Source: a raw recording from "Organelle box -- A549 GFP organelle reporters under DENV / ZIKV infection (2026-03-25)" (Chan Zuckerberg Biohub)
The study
Live A549 human lung adenocarcinoma cells, each well carrying one GFP-tagged organelle marker, were imaged in 3D every 6 h under four conditions: two uninfected replicate wells, dengue virus and Zika virus. The collection lets one marker be compared across conditions.

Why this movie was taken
It is one uninfected control field (well A2) among 16 control, 9 dengue and 9 Zika fields with this marker; it was not chosen for what it shows and may be uneventful. Left: GFP-tagged H2BC21, marking chromatin, as the archive's maximum projection, which may not span the cells' whole depth. Right: one plane of label-free phase, reconstructed from brightfield. Spinning-disk confocal, 0.353 µm per pixel. Only 4 frames, at 0, 6, 12 and 18 h after the first; filming began a few hours after virus was added to the infected wells. Cells can move, divide or detach unseen between frames. Fluorescence is reduced in size, with gamma 0.7 and fixed contrast; the brightest parts can saturate. No correction for bleaching, drift or focus was added. Fields of one well may overlap and are not independent replicates.

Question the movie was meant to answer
Without virus, what do the chromatin signal and the cells look like over 18 h, and what, if anything, changes, as a baseline for the infected wells?

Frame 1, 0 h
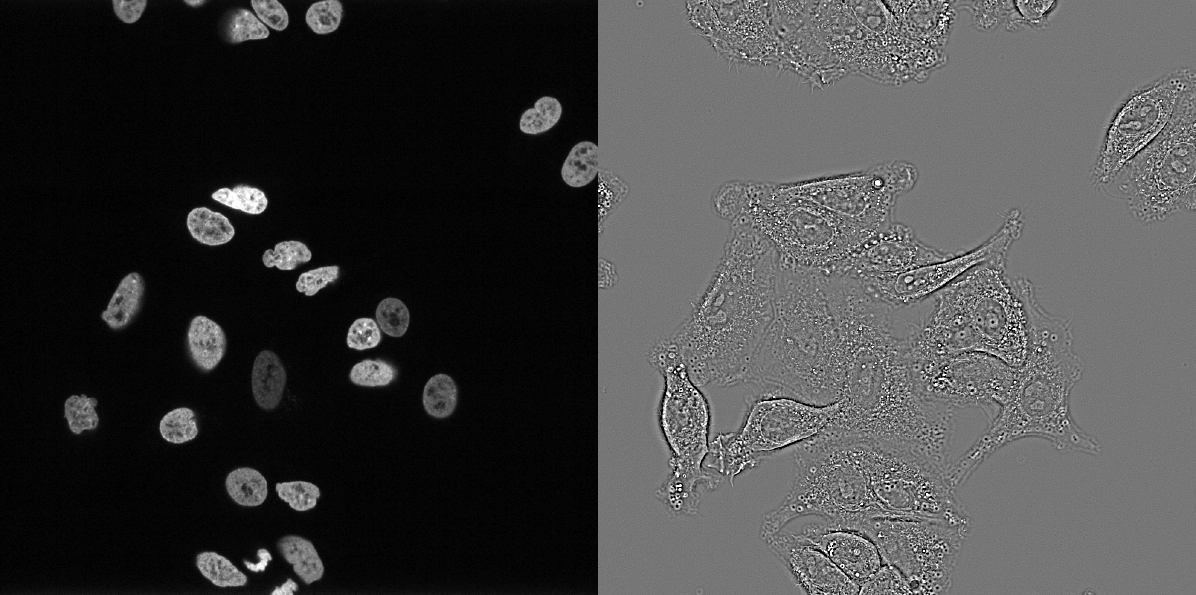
These A549 cells carry their chromatin marker inside the nucleosome. H2BC21 is a core histone, so the GFP follows DNA packing: dense chromatin shines, while nucleoli, poor in DNA, remain as dark holes. In dividing cells elsewhere, the same label condenses into compact chromosomes, then spreads again as daughter nuclei re-form. Dengue and Zika replicate their RNA on ER membranes, so stress, cell-cycle shifts or death could alter chromatin indirectly. A direct route also exists: in dengue-infected liver cells the capsid protein enters the nucleus, binds core histones including H2B and disrupts nucleosome formation (PMC3164731). This field asks how much change occurs without virus.

The population is mostly in interphase, with finely mottled chromatin and clear nucleoli. Several nuclei are lobed or notched, so irregular shape already belongs to the baseline in this aneuploid cancer line. Nuclei also differ severalfold in signal, probably from unequal tagged-histone expression, with DNA content and nuclear thickness contributing. At the lower edge, two very bright, compact, ragged chromatin masses lie close together, each in its own smoothly outlined cell beside a shared border. They are most likely sister chromosome sets in telophase, with cytokinesis under way; a dying pair is less likely.

The cells grow as subconfluent islands, with thin spread margins, some spindle-shaped members and bare substrate around them, leaving room to migrate and multiply.

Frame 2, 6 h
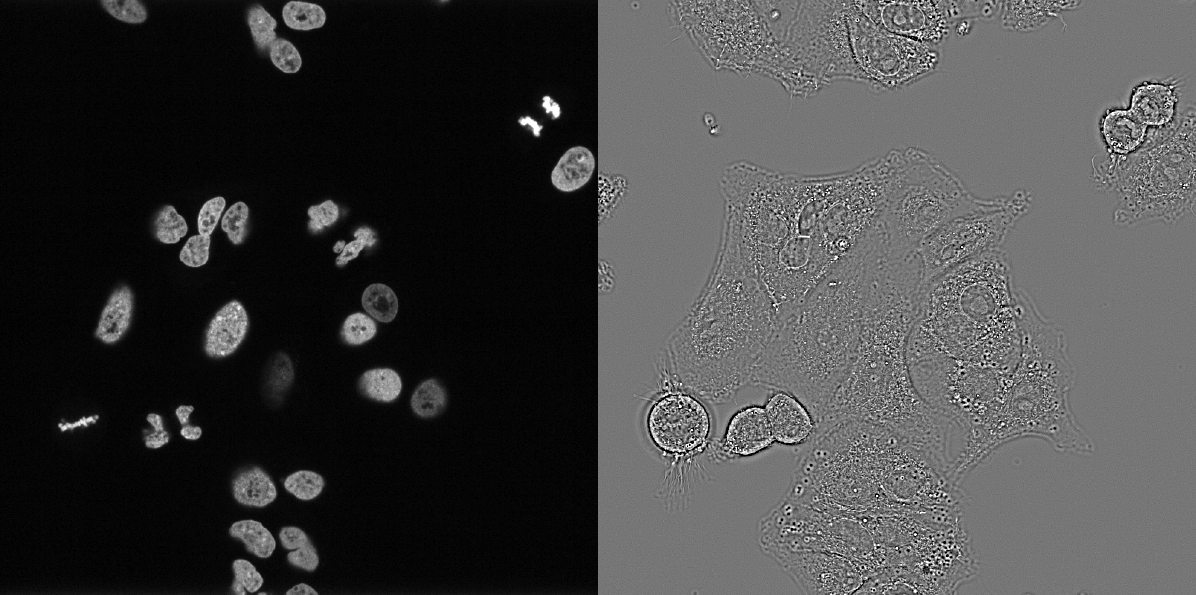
The uninfected cells are actively proliferating, and three divisions are caught at successive steps. At the left edge of the main island, a once-elongated cell has rounded up on retraction fibres, its chromatin aligned in an edge-on metaphase plate. In the upper right, a formerly flat cell has pinched into two, each half holding a bright, still condensed chromosome set, so it is in late anaphase or telophase. Beside the metaphase cell, paired daughters are further along: they remain round, but their lobed nuclei have dimmed and regained interphase texture as chromosomes decondense. All three probably came from cells with notched or lobed nuclei at 0 h, so irregular shape did not prevent mitotic entry.

Other divisions probably passed unseen. In the island's upper left, four smaller interphase nuclei have replaced a large nucleus and its very bright, bilobed or overlapped neighbour, and none is as bright as that neighbour was. At least one division there would explain this, as chromatin is shared between daughters, though arrivals cannot be excluded. The bright masses at the lower edge have given way to interphase nuclei, which favours division over death there, though the gap prevents tracking.

Near the upper right of the island, one spindle-shaped cell's nucleus is strongly lobed, with a small chromatin body beside it, possibly a micronucleus. Condensation alone therefore cannot signal viral damage.

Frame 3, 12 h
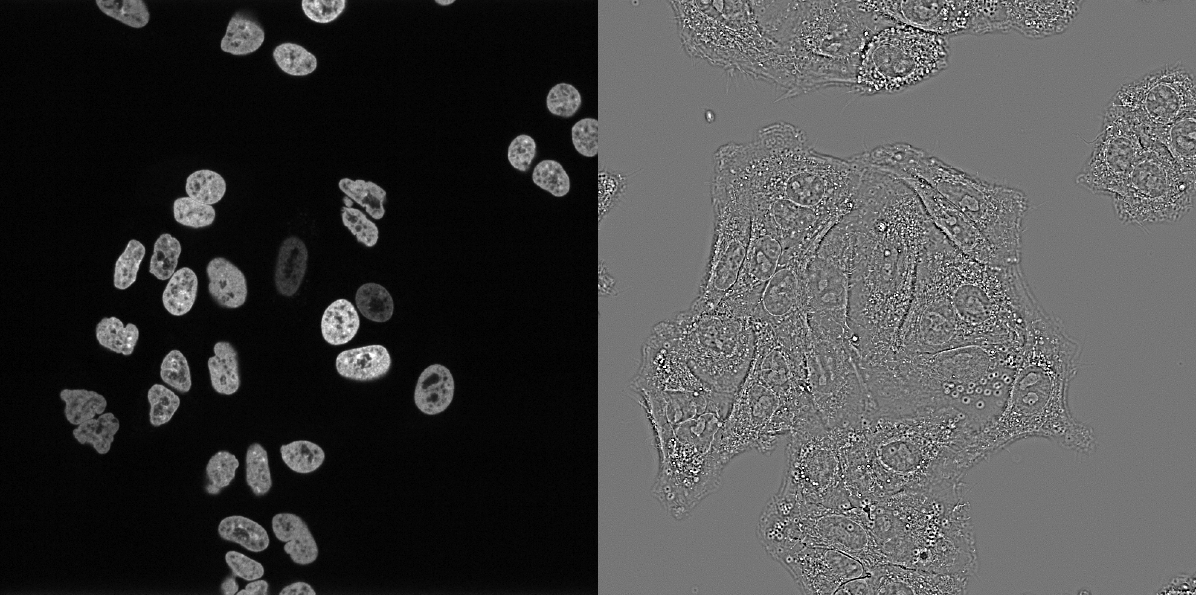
The cells caught dividing at 6 h have probably completed mitosis and returned to interphase, and no mitotic cell is visible now. Where the metaphase plate lay, at the island's left edge, two adjacent nuclei are broad, folded and relatively dim, as expected when condensed chromosomes decondense within re-formed, flattening nuclei. Their neighbours, probably the earlier daughter pair, have grown and regained clear nucleoli, and all these cells have reflattened into the island.

The upper-right group now has four modest-sized interphase nuclei: probably the telophase daughters plus either an unseen division of the large neighbouring nucleus or arrivals. Nuclei rise from roughly 31 to 37, which suggests further unseen divisions, though edge crossings contribute.

Other cells appear to be building up chromatin. On the island's right side, three nuclei have enlarged and brightened, each reaching about 1.8 times its 0 h summed signal. Histone deposition through S phase could explain this, although flattening and focus also affect the projection. Two dim nuclei did not follow, so expression differences persist.

A small chromatin body lies between the lobed nucleus and its neighbour; a persisting micronucleus is plausible, but its parent nucleus is uncertain. One spread cell holds a cluster of round vacuole- or droplet-like bodies. Similar bodies already lay around this nucleus at 0 and 6 h, so they belong to the uninfected baseline.

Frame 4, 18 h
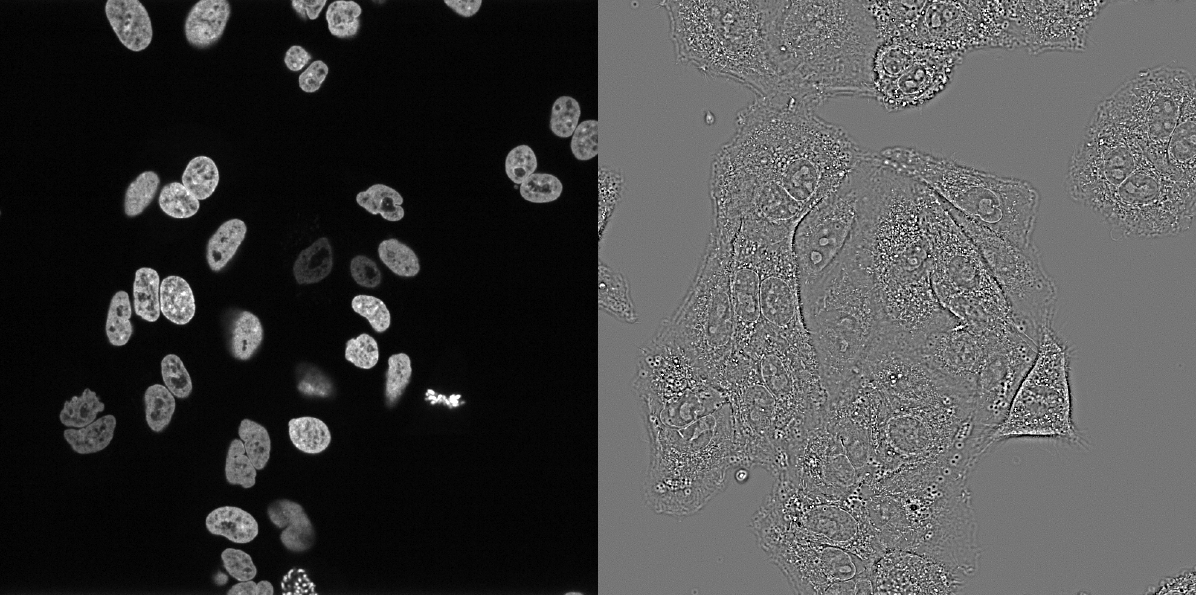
The uninfected population is still cycling at 18 h, and mitosis has reappeared. At the island's right edge, the cell whose large interphase nucleus had brightened by 12 h has probably entered mitosis: its chromatin is now a ragged, intensely bright band, as in late prometaphase or early metaphase. Its body has drawn in between anchored corners but has not rounded fully. In HeLa cells rounding begins before chromatin visibly condenses (PMC3763371), so strong adhesion is a likelier reason than early timing; abnormal condensation remains possible. At the lower edge, a nucleus has condensed into many separate bright segments within an intact outline, with its cell still spread, as in prophase; early death is less likely. The compact, single-nucleus cell at the top has given way to two small, close nuclei, which suggests a completed, unseen division. Where two enlarged, bright nuclei lay on the island's right, three smaller ones now lie, probably after another.

Nuclei now number roughly 40, and the main island has spread upward to meet its neighbour, narrowing the open substrate. The lobed nucleus persists, but its small companion is no longer distinct; reincorporation cannot be inferred. A tiny chromatin body lies beside one upper-right nucleus, another possible micronucleus.

Several nuclei are partly blurred, probably through depth or movement rather than chromatin loss. This baseline is growth and sporadic mitosis, without obvious widespread death.

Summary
These A549 cells package their DNA on nucleosomes, some carrying GFP-tagged H2BC21, so the chromatin signal follows packing. It is finely mottled with dark nucleoli in interphase and intensely compact in mitosis. At 0 h, roughly 26 nuclei lay in subconfluent islands, mostly in interphase, with two condensed masses at the lower edge that were most likely sister chromosome sets in telophase. At 6 h, three divisions stood at different stages: a rounded metaphase cell, a late anaphase or telophase pair, and daughters with decondensing chromatin; four nuclei in the upper left, where two nuclear profiles had been, suggest at least one unseen division. By 12 h, the dividing cells had probably returned to interphase and spread again; no mitotic cell was visible, nuclei numbered about 37, and three right-side nuclei had reached about 1.8 times their 0 h signal. At 18 h, there were about 40. One of those three cells was probably in prometaphase or metaphase, and a nucleus at the lower edge was probably in prophase. Growth and spreading joined the main island to its upper neighbour, as cell cover rose from about 50% to 64% of the field. Edge crossings affect the counts, and most divisions must be inferred across 6 h gaps.

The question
The movie answers the question partly. Without virus, interphase chromatin stays mottled with clear nucleoli in all four frames, while nuclear number rises about 1.5-fold and the islands expand. The clearest changes are mitotic: condensation and rounding at 6 h, recovery at 12 h, and renewed condensation at 18 h. Individual nuclei can also brighten nearly twofold before dividing. Lobed nuclei, unequal brightness, droplet-like bodies and possible micronuclei also occur here, so none alone indicates infection. No widespread death or detachment is evident. This calm field is not the whole baseline: one field of the other uninfected well contains a cluster of fragmented nuclei with many small chromatin bodies. One field with four time points cannot give mitotic rates, normal variation or subtle intensity trends, and infected wells are not shown.

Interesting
1. Irregular nuclear shape may recur through division. A ragged nucleus at the left edge at 0 h probably became the 6 h metaphase cell, and its likely daughters are folded at 12 and 18 h, whereas the neighbouring daughter pair is smoother. A heritable lamina or chromosomal defect could explain this, as could local crowding or tension. Confidence: moderate for shape, low for cause. Test: frequent lineage imaging, then lamin staining and karyotyping.

2. Mitotic rounding varies. The metaphase cell at 6 h is spherical, but the condensed cell at 18 h remains angular and anchored. A second field of the same well also has condensed chromosomes in incompletely rounded cells at 18 h. In HeLa cells rounding begins before visible condensation (PMC3763371), so strong adhesion or contact with neighbours is a better guess than early timing. Confidence: moderate for variation, low for cause. Test: minute-scale imaging with tubulin and focal-adhesion markers.

3. Histone signal may foreshadow division. Three nuclei rose about 1.8-fold in summed signal from 0 to 12 h; one cell was then condensed at 18 h, and smaller nuclei replaced the other two, while two dim nuclei fell. S-phase histone deposition would fit, but flattening and focus also alter a projection. Confidence: low to moderate. Test: full-depth sums with a DNA dye or an S-phase reporter.

